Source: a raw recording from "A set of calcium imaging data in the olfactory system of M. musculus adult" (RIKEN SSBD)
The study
In vivo two-photon GCaMP imaging at several stages of the adult mouse olfactory system, comparing activity during nasal airflow (natural breathing, artificial sniffing or continuous flow) and during odors at several dilutions.

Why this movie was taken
It is one recording of many, apparently a carvone trial (1:1000, dilution inferred from the file name; "_2" is probably a trial number). A living, tracheotomized mouse expresses GCaMP3, inferred to be in mitral/tufted cells (dendrites in glomeruli), in the olfactory bulb. Artificial sniffing is inferred at one cycle per 0.6 s. Both panels show the same 509 x 509 µm field (1.99 µm per pixel). Left: gray fluorescence, fixed contrast. Right: dF/F against the mean of 48-53 s, 4 µm blur, detector offset not subtracted: black no change, red +30%, yellow +80%, white +150% or more, blue -25%, cyan -50%. There are 88 frames, 0.429 s apart (3-frame running mean), from 39.9 to 77.3 s of an 81 s recording. Stimulus times are not recorded; onset near 55 s is inferred from sampled trials of the series. There is no motion or bleaching correction. Single sniffs cannot be resolved; fast flicker or banding may be aliasing.

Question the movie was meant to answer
Does fluorescence change around the inferred time of carvone delivery, and if so where, in which direction and for how long?

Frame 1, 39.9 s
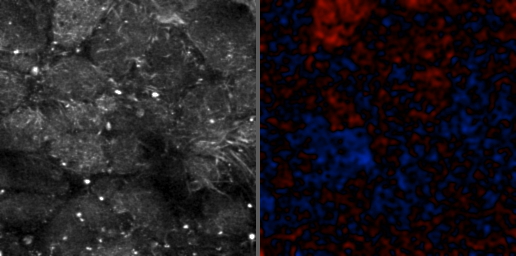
The glomerular layer of the olfactory bulb is at work here before the inferred odor delivery. Each rounded patch of textured neuropil, roughly 80-120 µm across, is probably one glomerulus. From other work, axons of sensory neurons sharing one odorant receptor converge there and release glutamate onto mitral and tufted cell dendrites, while periglomerular and short-axon cells inhibit or couple neighbouring units. GCaMP3, inferred to be in the mitral/tufted cells, reports calcium entering their tufts during depolarization and spiking. Darker gaps between patches probably hold unlabelled periglomerular cells and vessels; the fine fibres may be dendrites, and the bright specks are unidentified.

Artificial sniffing should drive air through the nose continually, and airflow alone can excite some sensory neurons mechanically. Carvone will then test which glomeruli its receptors feed, and which are suppressed through inhibition or loss of airflow drive.

At present the tufts are not uniformly quiet. One large glomerulus at the edge of the field sits about 10% above its 48-53 s reference, while a bright central-side glomerulus and its neighbour sit about 5% below theirs. Because these differences follow glomerular outlines, they probably reflect unit-specific sniff-driven or spontaneous activity; one frame cannot show how long they last, and the tissue is displaced too little for movement to explain them. Elsewhere the signal is mostly fine-grained noise.

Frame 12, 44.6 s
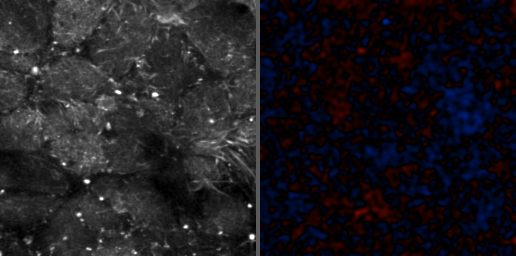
Before the inferred odor delivery, the mitral/tufted tufts keep fluctuating unit by unit, and two glomeruli follow a repeating beat. The large edge glomerulus loses its excess calcium signal within a second, then regains about half of it near 41.6 and 42.9 s. The bright central-side glomerulus swings from about -6% to +5% by 40.8 s and rises again near 42.0 and 43.8 s, roughly out of step. The 1.5 s recurrence is what a 0.6 s sniff sampled every 0.429 s would produce, and in repeat carvone trials the same two units beat out of step in the same way. Airflow therefore probably drives both at different sniff phases. Frame averaging passes only about a fifth of such a beat, so the real modulation is likely larger.

Slower change appears elsewhere: the rounded glomerulus above the fibre bundle sinks from about 42.5 s to roughly -7% near 44.2 s, while a small patch of neuropil deeper in the lower field stays mildly above. The first could reflect weaker sensory drive or periglomerular inhibition, or simply higher activity during the later reference period.

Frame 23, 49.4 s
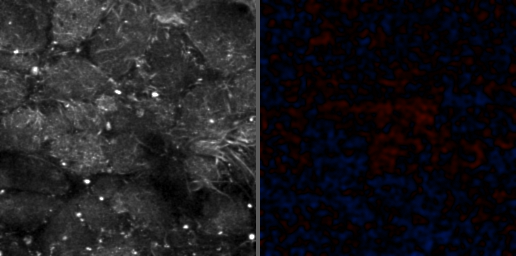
The mitral/tufted tufts are still fluctuating weakly, and the activity passes from one glomerulus to another without any common rise before the inferred carvone delivery. The clearest event is a rise of about 5% at 45.1-46.3 s in the neuropil just above the bright central-side glomerulus, which fills its own outline. The bright glomerulus itself rises at 46.8 s, relaxes by 47.6 s and rises again at 48.1 s, continuing its 1.5 s beat. The rounded unit above the fibre bundle recovers from its dip to about +3% by 46.3 s, so its low calcium was a temporary lull rather than the lasting offset I considered. A dim glomerulus in the upper field is briefly raised at 47.2-48.1 s, and a neighbour on the upper central side dips at 48.5 s.

Such brief, unit-sized changes fit airflow-driven or spontaneous receptor input, probably shaped by periglomerular inhibition. At 49.4 s dim central neuropil is mildly raised, but its straight upper border cuts across glomeruli along the scan lines. That edge more likely marks when activity changed during the scan than an anatomical boundary. The fine structure stays in place, and no unit holds a sustained response.

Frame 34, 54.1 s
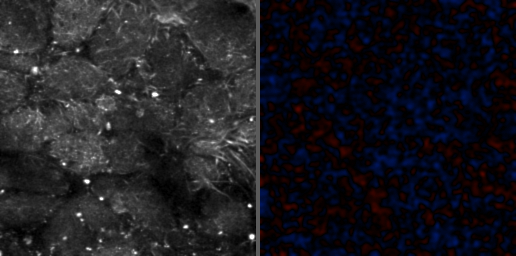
The mitral/tufted tufts stay in their unsynchronised baseline state, with no carvone-like response up to 54.1 s. The straight-edged central rise of 49.4 s has gone by 50.2 s and does not persist. At 51.1 s a rounded glomerulus above the fibre bundle and, across the field, the bright central-side glomerulus with its neighbour are weakly raised together. They then fade, and the large oval unit above the bright one is raised at 51.9-52.4 s. By 53.2 s a lower-corner glomerulus is up while the unit beside the fibre bundle is down.

A small neuropil patch in the lower field is raised at 50.2 s, lowered at 51.9-52.4 s and slightly raised again at 54.1 s. A rise right beside its dip could mean separate tufts with opposite activity, but a slight tissue shift would also give such a pair.

These outlines favour unit-specific airflow-driven or spontaneous input, perhaps with periglomerular inhibition. Most of this interval forms the reference, so only departures from its own mean show. The faint, diffuse central dip at 54.1 s is too near noise to call inhibition.

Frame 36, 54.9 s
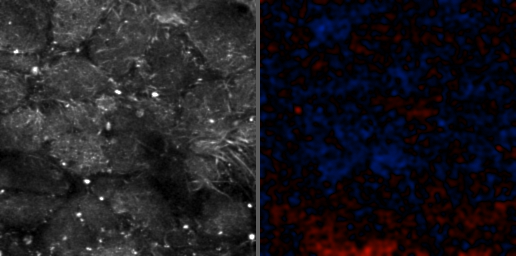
The mitral/tufted tufts show their first organised calcium rise, probably the beginning of the carvone response. At 54.5 s only scattered neuropil in the lower field is slightly raised. By 54.9 s the rise reaches about +15-20% along the lower edge, while the lower glomeruli just above it have gained only a few percent. Receptor axons releasing glutamate onto many tufts would produce this, although a change in airflow is also possible. Its extent need not map the carvone-sensitive units: if lines are scanned from top to bottom, onset during one scan would appear first at the lower edge, and frame averaging dilutes it to about a third.

Meanwhile, the neighbour of the bright central-side glomerulus falls to about -5% at 54.5 s, and the bright unit follows more weakly by 54.9 s. A bright upper glomerulus is also lowered at both times. The neighbour's dip overlaps the faint one at 54.1 s, which I dismissed as near noise, so it may have been real. Periglomerular or short-axon inhibition could cause these falls, but they precede most of the rise, so a trough in sniff-driven activity remains plausible.

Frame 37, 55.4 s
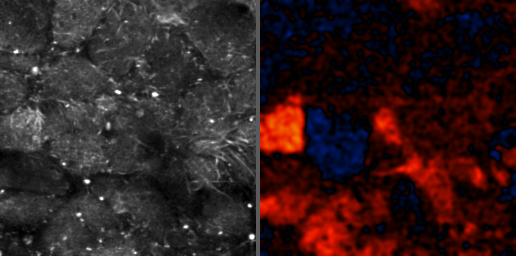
The carvone response is probably now selective by glomerulus. An edge unit beside the bright glomerulus jumps from near reference at 54.9 s to roughly +40% at 55.4 s and stops sharply at its outline. Its fine processes brighten too, so calcium is entering its mitral/tufted tufts, presumably because carvone-sensitive receptor axons are releasing glutamate there. Lower glomeruli rise by about 20%, and a small central patch joins them. The branching rise through the dim tissue near the fibre bundle may be active dendrites, though low baseline fluorescence inflates its relative change. Most of the upper field stays near reference, which earlier scanning of those lines could partly explain.

The bright unit and the neuropil just above it remain mildly below reference, against the activated edge unit. Lateral inhibition through short-axon and periglomerular cells could sustain this, but the dip began before the edge unit's rise, so that response is unlikely to have started it. The bright unit's other neighbour has already returned to about reference.

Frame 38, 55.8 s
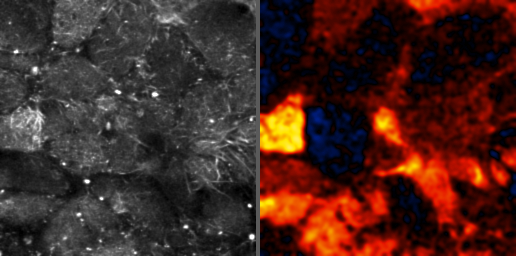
The carvone response is probably a nearly abrupt recruitment of the same glomeruli, with a second wave beginning in the upper field. The edge unit goes from about +40% to +75% and brightens visibly in raw fluorescence, yet still stops at its outline. Because each frame averages three scans, equal increments like these are what a single jump to about +110% would produce, so they need not mean that calcium builds over successive sniffs. The small central patch, the branching processes near the fibre bundle and the lower glomeruli strengthen together in the same way, as tufts receiving receptor input simultaneously would.

A glomerulus at the upper border grows to about +30%, and the bright upper glomerulus that dipped earlier is now mildly raised, so its dip was brief. A thin streak above the central patch, perhaps a dendrite, is newly raised. Streaks within the fibre bundle also rise, to about +13% overall.

The unit bordering the edge responder stays below reference, but its dip becomes patchier and shallower. Inhibition scaling simply with the responder's activity would predict the opposite, though weak excitation or scattered fluorescence could mask it.

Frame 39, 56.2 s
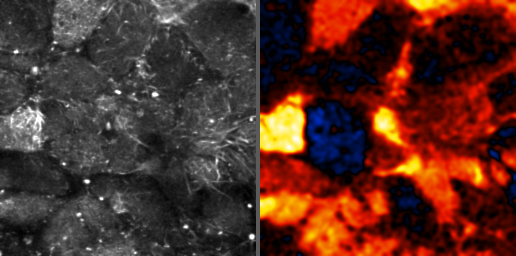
The carvone response now reaches the upper field, while earlier units near their plateau. The bright upper glomerulus, about +10% at 55.8 s, reaches about +35% across its whole outline. It passes half of its rise roughly 0.4 s after the edge unit, about one frame, and repeat trials show a similar lag. A later sniff phase, weaker receptor drive or relief from early inhibition would fit. In other work using artificial inhalation, glutamate onset latencies also span a few hundred milliseconds across glomeruli (PMC8059884). The edge unit and small central patch approach +100%, and the patch's tapered end and the streak above it brighten along their length, as calcium entering dendrites would make them do. The lower glomeruli rise only a little more.

The unit beside the edge responder falls more deeply and evenly within its outline, to about -7%, so the shallowing I noted at 55.8 s was brief and no longer argues against inhibition. Periglomerular or short-axon cells may suppress its tufts or its receptor terminals. Reduced airflow-driven input is at least as plausible: elsewhere, mitral/tufted calcium suppression nearly always accompanied a fall in the glutamate they received (PMC8059884).

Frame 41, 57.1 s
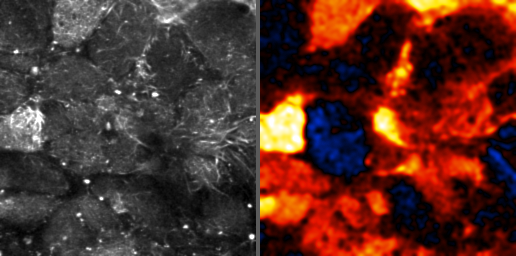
The carvone response is probably splitting into transient and sustained glomeruli. The lower central glomeruli and the branching processes near the fibre bundle, among the first to rise, drop through 56.7 s from about +45-50% to +25-30%, so calcium clearance outpaces entry there. The paired lower glomeruli do not share this: the upper one still rises, and the lower one eases only slightly. Receptor adaptation or feedback inhibition of receptor terminals could end the transient units' drive. Over the same second the bright upper glomerulus climbs to about +50%, the rounded unit above the fibre bundle strengthens mildly, and the edge unit and central patch hold near +110-120%. Because these changes run in opposite directions, a uniform fall in odor or airflow would not explain them; receptor affinity and local circuits probably set each time course.

The unit beside the edge responder stays suppressed, and a lower-field patch dips slightly further. The fibre bundle turns from about +13% to -9% within a second, its raised streaks giving way to lowered ones. The same reversal recurs in repeat trials while the tissue barely moves in the image plane, so calcium probably rises and then falls there, although a stimulus-locked focus change is not excluded.

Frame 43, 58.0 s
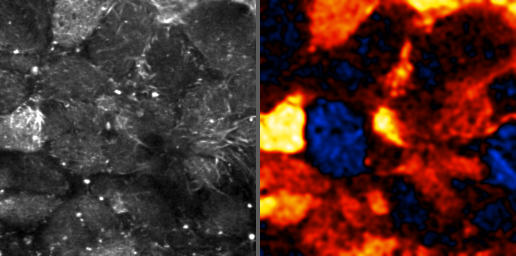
The carvone response is probably settling into sustained activity in some glomeruli while suppression consolidates in others. The edge unit and central patch ease slightly but stay near +110% and +95%, and the bright upper glomerulus holds near +40%, so receptor input probably still balances calcium clearance in those tufts. The lower central glomeruli now largely level off near +20%, so their steep decline has not continued. The branching processes near the fibre bundle keep fading, and the streak above the central patch begins to weaken, so dendritic calcium is falling there while nearby tufts remain active.

The unit beside the edge responder becomes more uniformly suppressed, to about -10%. Periglomerular or short-axon inhibition of its tufts or terminals would produce this, though reduced airflow-driven input would look similar. The fibre bundle's dip fills in and widens beyond its stripes to about -14%. Sideways tissue drift predicts a change of only about 2%, so real suppression, or a shift in focus, is likelier. The lower-field dip becomes patchier instead of deepening further.

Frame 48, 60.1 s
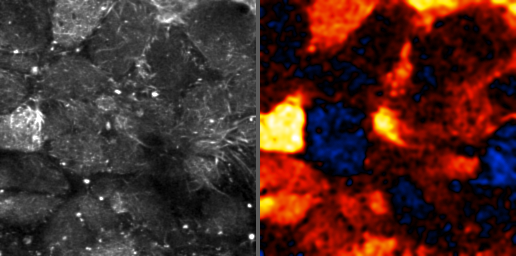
The carvone response is probably narrowing to its most strongly driven glomeruli, about five seconds after the inferred onset. The edge unit stays near +110%, so its receptor axons are apparently still releasing glutamate with little adaptation, while the central patch eases from about +100% to +85% and the bright upper glomerulus stays near +40%. Weaker responses decay: the branching processes fall to about +10%, leaving the glomerulus beside the fibre bundle raised on its own near +30%. The rounded unit above the bundle, which was still strengthening at 57 s, now declines gradually, and the streak above the central patch weakens further. Partial receptor adaptation or feedback inhibition of terminals could drop weak inputs first, although small signals also reach noise sooner.

The unit beside the edge responder remains suppressed but becomes patchier along its upper part by 60.1 s. Because its active neighbour has barely changed, the inhibition may be relaxing independently, or this may be only fluctuation. The fibre bundle's dip holds steady near -14%, which argues for sustained suppression rather than progressive drift.

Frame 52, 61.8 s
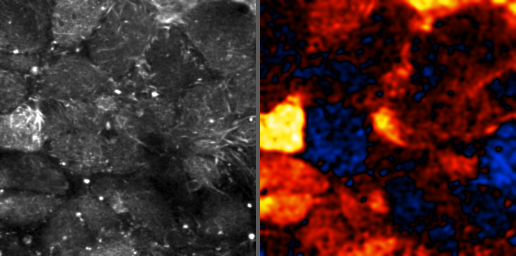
The carvone response is probably weakening in the late-recruited upper glomerulus while others are maintained. The bright upper glomerulus falls steadily from near +40% to about +18% and becomes patchy. Its later rise and early decline would fit weak receptor drive that adapts, or feedback inhibition of its terminals. The central patch eases from about +75% to +60% and the streak above it keeps fading, whereas the edge unit stays near +100%.

The paired lower glomeruli below the edge unit hold instead of strengthening: the upper one stays near +30%, and the lower one swings between about +40% and +50%, as sniff-timed input sampled by this scan would. With other units declining, a uniform drop in odor cannot explain this; receptor adaptation and inhibition probably differ from unit to unit.

The unit beside the edge responder stays suppressed, so its patchiness at 60.1 s was probably fluctuation rather than relaxing inhibition. Shallow dips spread through the dim neuropil below the fibre bundle by 61.4 s, where reduced drive, inhibition or a small focus shift could contribute.

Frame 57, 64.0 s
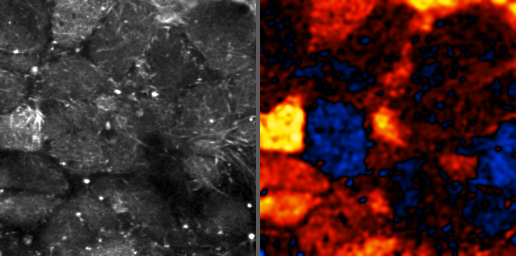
The carvone response is probably in a slowly decaying plateau, nine seconds after the inferred onset, and units still follow separate courses. The central patch stays between about +55% and +65%, while the streak above it keeps thinning, so calcium clearance slightly outpaces entry in that process. The edge unit eases from about +95% to +85%, and the paired lower glomeruli hold, so their receptor axons are apparently still driving the tufts.

The bright upper glomerulus stops declining and fills in again slightly, to about +24%, so my reading that the response was weakening steadily there was premature. Renewed receptor drive or partial release from inhibition could explain this, though the change is close to its sniff-timed fluctuation.

The unit beside the edge responder stays suppressed by about 10% within a sharp outline, while neuropil bordering its far side becomes faintly raised from 63.1 s. This favours suppression confined to that unit over tissue-wide dimming. The lower-field dip instead breaks up, perhaps because inhibition there is relaxing, though it is shallow enough for noise to matter.

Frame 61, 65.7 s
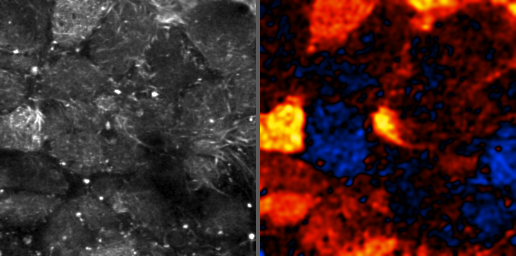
The carvone response is probably being reshuffled among units rather than simply decaying, so my "slowly decaying plateau" no longer fits the central patch. That patch regains intensity from 64.4 s, from about +55% to +75%, and its taper sharpens into a thin process, visible in raw fluorescence too, as renewed calcium entry along a dendrite would produce. A slight focus shift bringing the process into the imaged plane is a serious alternative, because the streak just above it fades further at the same time.

The bright upper glomerulus swings up to about +33% by 65.7 s, while the edge unit eases from about +80% to +70%; sniff-timed fluctuation contributes to both. The upper of the paired lower glomeruli weakens steadily to about +15%, its partner eases less, and the glomerulus beside the fibre bundle fades. Local inhibition or receptor adaptation could lower these units separately.

The unit beside the edge responder stays suppressed, though more shallowly across its upper part by 65.7 s. The faint rise along its far side also fades, so that was probably fluctuation.

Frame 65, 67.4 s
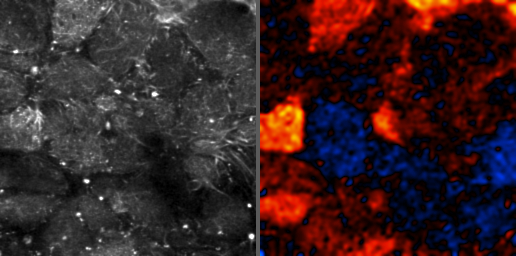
The carvone response probably begins a shared decline at the end of this interval, about 12 seconds after the inferred onset. The edge unit eases from about +80% to +70% by 67.0 s, then drops within one frame to roughly +47%. The paired lower glomeruli weaken at the same moment along with neighbouring lower neuropil. The central patch starts earlier, losing its thin taper and core intensity from 66.6 s and reaching about +38%. Falling receptor input as odor ends would lower calcium across these tufts together, with GCaMP3 decay and frame averaging slowing the visible loss; a trough in sniff-driven input is also possible.

The bright upper glomerulus barely changes in the last frame, staying near +24%, which later sampling of lower units could explain if lines are scanned from top to bottom. The unit beside the edge responder is still suppressed, but its lower part already eases from about -12% to -8% as the neighbours fall. Dips also spread through dim neuropil below the central patch, where low baseline may exaggerate them.

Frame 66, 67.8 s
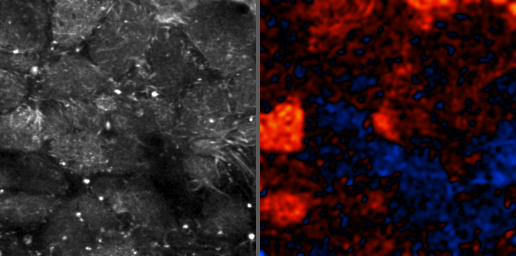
The carvone response is now switching off in both directions, which strengthens the view that odor delivery has ended. Calcium falls together across the excited tufts: the edge unit drops to about +34%, and the central patch and lower glomeruli weaken. The bright upper glomerulus, which had barely changed at 67.4 s, falls to roughly +13%, so its apparent lag was short and fits scan order or frame averaging.

At the same moment the unit beside the edge responder loses most of its suppression. Its lower part returns almost to reference and brightens in raw fluorescence, while its upper part and the neuropil below the central patch stay about 5-8% low. Release therefore accompanies the fall of excitation instead of clearly trailing it. Tufts freed from periglomerular or short-axon inhibition would recover this way, as would tufts regaining airflow-driven input. The patchy release suggests that the suppressed area holds more than one glomerulus. Opposite changes in neighbouring units argue against simple dimming or a uniform loss of airflow.

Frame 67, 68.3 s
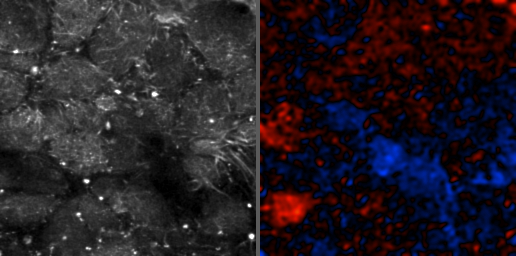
The carvone response has now largely ended as excitation, while suppression persists in places, so "switching off in both directions" at 67.8 s was too simple. The edge unit loses about two thirds of its remaining excess, to roughly +11%, and becomes patchy, while the central patch falls almost to reference. Receptor input has probably stopped, leaving tuft calcium to be cleared at a rate blurred by GCaMP3 decay and frame averaging. The bright upper glomerulus reaches reference and dips slightly below it along its lower part, perhaps through lingering inhibition, though this is near noise.

The lower of the paired lower glomeruli keeps about +19% and is now the strongest responder, while its upper partner has returned to reference. Later scanning should make it look further decayed, so its slower fall suggests longer receptor drive or slower calcium clearance.

The upper suppressed area stays low, and the dim neuropil below the central patch deepens to about -14%. It falls to a similar depth in repeat trials, so a response there is likelier than tissue drift. Prolonged periglomerular or short-axon inhibition, or loss of sensory drive, could cause it.

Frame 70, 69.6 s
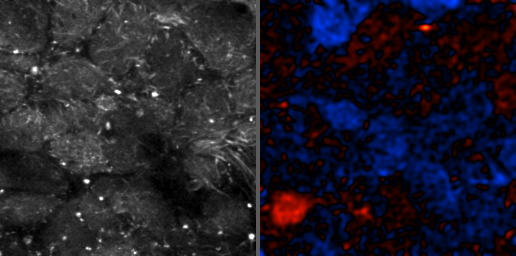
After the carvone response, some mitral/tufted tufts now fall below baseline instead of simply returning to it. The bright upper glomerulus sinks across its whole outline to about -14% by 69.6 s, so the slight dip I called near noise at 68.3 s was the start of a real undershoot. A second unit at the upper border falls alongside it to about -12%, while the large glomerulus between them stays faintly raised, arguing against uniform dimming. Lingering periglomerular inhibition, post-excitatory hyperpolarization, or adapted receptors that no longer respond to airflow could cause this. The edge unit, though driven harder, is only just passing its reference, so undershoot depth does not follow prior excitation.

The lower of the paired lower glomeruli holds at about +13-19%, suggesting maintained input rather than just slow clearance.

The dim neuropil below the central patch recovers partway, to about -9%, while the upper suppressed area deepens from about -5% to -10%, so suppression follows different courses in different places.

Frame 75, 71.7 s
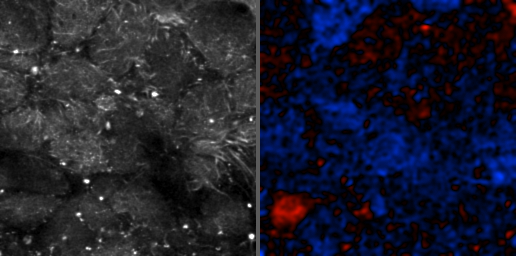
The mitral/tufted tufts hold a quiet aftermath of the carvone response, and the undershoot now extends to strongly driven units. The bright upper glomerulus stays near -12% for the whole interval, so its undershoot has lasted over two seconds, longer than a single sniff trough. The edge unit and central patch also sink to about -6 or -7%, so even these strongly excited tufts undershoot, though more shallowly. Lingering periglomerular inhibition or receptor terminals still adapted to airflow would both fit. The upper suppressed area eases only a little, from about -13% to -10%, with a less distinct outline by 71.3-71.7 s.

The lower of the paired lower glomeruli stays near +15%. Maintained receptor drive remains plausible, perhaps from residual odor, but a slow baseline shift is possible too.

The dim neuropil beside the bright glomerulus settles into a rounded dip of about -11% by 71.3 s, suggesting one weakly driven or inhibited unit. The fibre bundle's dip deepens again from about -5% to -11% while the tissue hardly moves in the image plane, so renewed suppression or a focus change is likelier than sideways drift.

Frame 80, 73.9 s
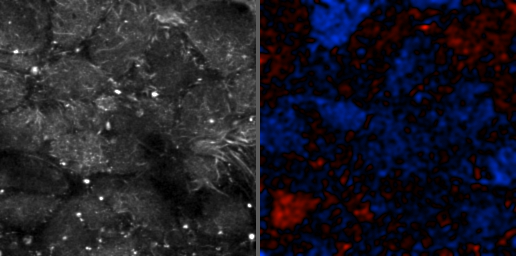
The mitral/tufted tufts remain in their altered state, and the units most suppressed after carvone have not recovered. The bright upper glomerulus stays between about -11% and -14%, evenly filled to its outline from 72.6 s, and the upper suppressed area stays near -10% with a sharper border. The edge unit also remains about 6% low. The slight easing I described at 71.7 s was therefore not a real recovery. Receptor terminals still adapted to airflow, or continuing periglomerular inhibition, could hold these tufts low for seconds.

The lower of the paired lower glomeruli is still about +10% some six seconds after the general decline. Repeat carvone trials leave the same unit raised and the same upper glomerulus lowered by similar amounts, so odor-linked aftereffects are likelier than random baseline wandering. The rounded dip in the dim neuropil breaks up, weakening my reading of it as one inhibited unit.

From 73.0 s a large upper-corner glomerulus rises weakly, while the rounded unit above the fibre bundle sits about 5% low beside its mildly raised edge neighbour, fitting renewed unit-specific baseline activity. The bundle's dip persists near -10%.

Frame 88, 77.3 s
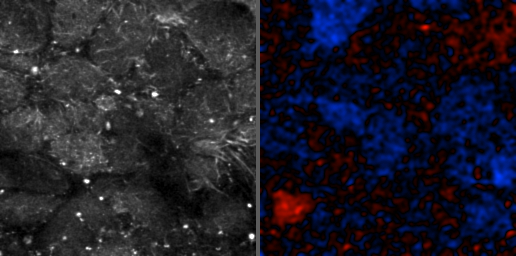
The mitral/tufted tufts have not fully returned to their pre-odor state when the movie ends, roughly ten seconds after the carvone excitation fell. The bright upper glomerulus stays near -12%, so its undershoot lasts at least eight seconds. Since the decline its 1.5 s sniff beat is only about half its pre-odor size, and repeat trials show the same, which favours receptor terminals that respond less to airflow over a slow baseline shift. The lower of the paired lower glomeruli behaves oppositely: it fluctuates between about +5% and +13%, and its beat is larger than before odor, as continuing sniff-timed drive, perhaps by residual odor, would produce.

The upper suppressed area varies more: its dip shrinks to about -4% by 75.2-75.6 s, then regains a clear outline near -11% by 77.3 s as the bright central-side glomerulus below returns to reference. Fluctuating airflow-driven input or inhibition fits better than one continuous aftereffect. The rounded dip beside that glomerulus also re-forms, so I discounted it as a unit too soon.

Overall, around the inferred delivery, selected glomeruli rose for about 12-13 seconds while others fell, some outlasting the excitation.

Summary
Sensory axons sharing one odorant receptor converge on a glomerulus and excite mitral/tufted tufts, while periglomerular and short-axon cells inhibit them. GCaMP3, inferred to be in those tufts, reports the resulting calcium. From 39.9 to about 54 s, the tufts fluctuate weakly; the bright upper and bright central-side glomeruli beat out of step every 1.5 s, as a 0.6 s sniff sampled by this scan would. A rise begins at the lower edge at 54.9 s and spreads upward within about a second, partly because of scan order and frame averaging. By 55.4 s an edge glomerulus is strongly active, while the unit beside it is below baseline. The bright upper glomerulus follows about 0.4 s later. At 60.1 s the edge unit is near +110%, the central patch near +85% and upper-border neuropil near +65%, but the early branching processes have faded to about +10%. These different courses suggest that receptor affinity, adaptation and local inhibition shape each unit. Excitation falls together from about 67.4 s and is mostly gone by 68.3 s. Some units remain low, and the lower of the paired lower glomeruli remains raised, at 77.3 s.

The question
Yes for the change itself, only partly for its cause. Fluorescence clearly changes around the inferred delivery, in both directions and by glomerulus. The edge unit, central patch, upper-border neuropil, bright upper glomerulus and several lower glomeruli rise (55.4, 60.1 s). The longest rises mostly last about 12-13 s, whereas the branching processes fade by about 60 s. The area beside the edge unit falls by roughly 5-12%, starting around 54.5-55.4 s, and its lower part recovers at 67.8 s. The 77.3 s frame shows offsets outlasting excitation, about -12% and +13% in two units. Two repeat carvone trials of the same field reproduce the main rises, dips and offsets, so they are stimulus-locked. Without a stimulus record or blank trial they cannot prove odor specificity, and calcium dips do not demonstrate inhibition.

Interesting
1. Suppression abuts the strongest responder, probably begins slightly before it, and releases unevenly, its lower part first (67.8 s). It could be inhibition of two units, or lost airflow drive; the suppressed unit beats with the sniff, and in other work mitral/tufted suppression nearly always accompanied reduced glutamate input (PMC8059884). Moderately sure of the pattern, unsure of the cause. Test: repeat trials with GABA blockers, and image glutamate release or receptor-axon terminals.

2. The bright upper glomerulus stays near -12% from about 69 s with its sniff beat roughly halved, while the lower of the paired lower glomeruli stays raised with a larger beat. Both recur in repeat trials, which argues against random baseline wandering. Receptor adaptation to airflow in one and residual odor drive in the other would fit, though prolonged inhibition remains possible. Moderate confidence in an aftereffect, low in its mechanism. Test: longer recordings, blank trials, and airflow pauses.

3. Dim neuropil near the fibre bundle is excited at 55.4 s, fades by 60 s, and is slightly below baseline at 67.8 s; the bundle itself turns from about +13% to -14% between 56 and 58 s. Dendrites there may receive excitation followed by inhibition. Sideways drift stays under a micrometre and predicts only about 2%, and repeat trials show the same reversal, but focus shifts and a dim baseline limit confidence to moderate. Test: motion-corrected volume imaging with sparsely labelled mitral and tufted cells.

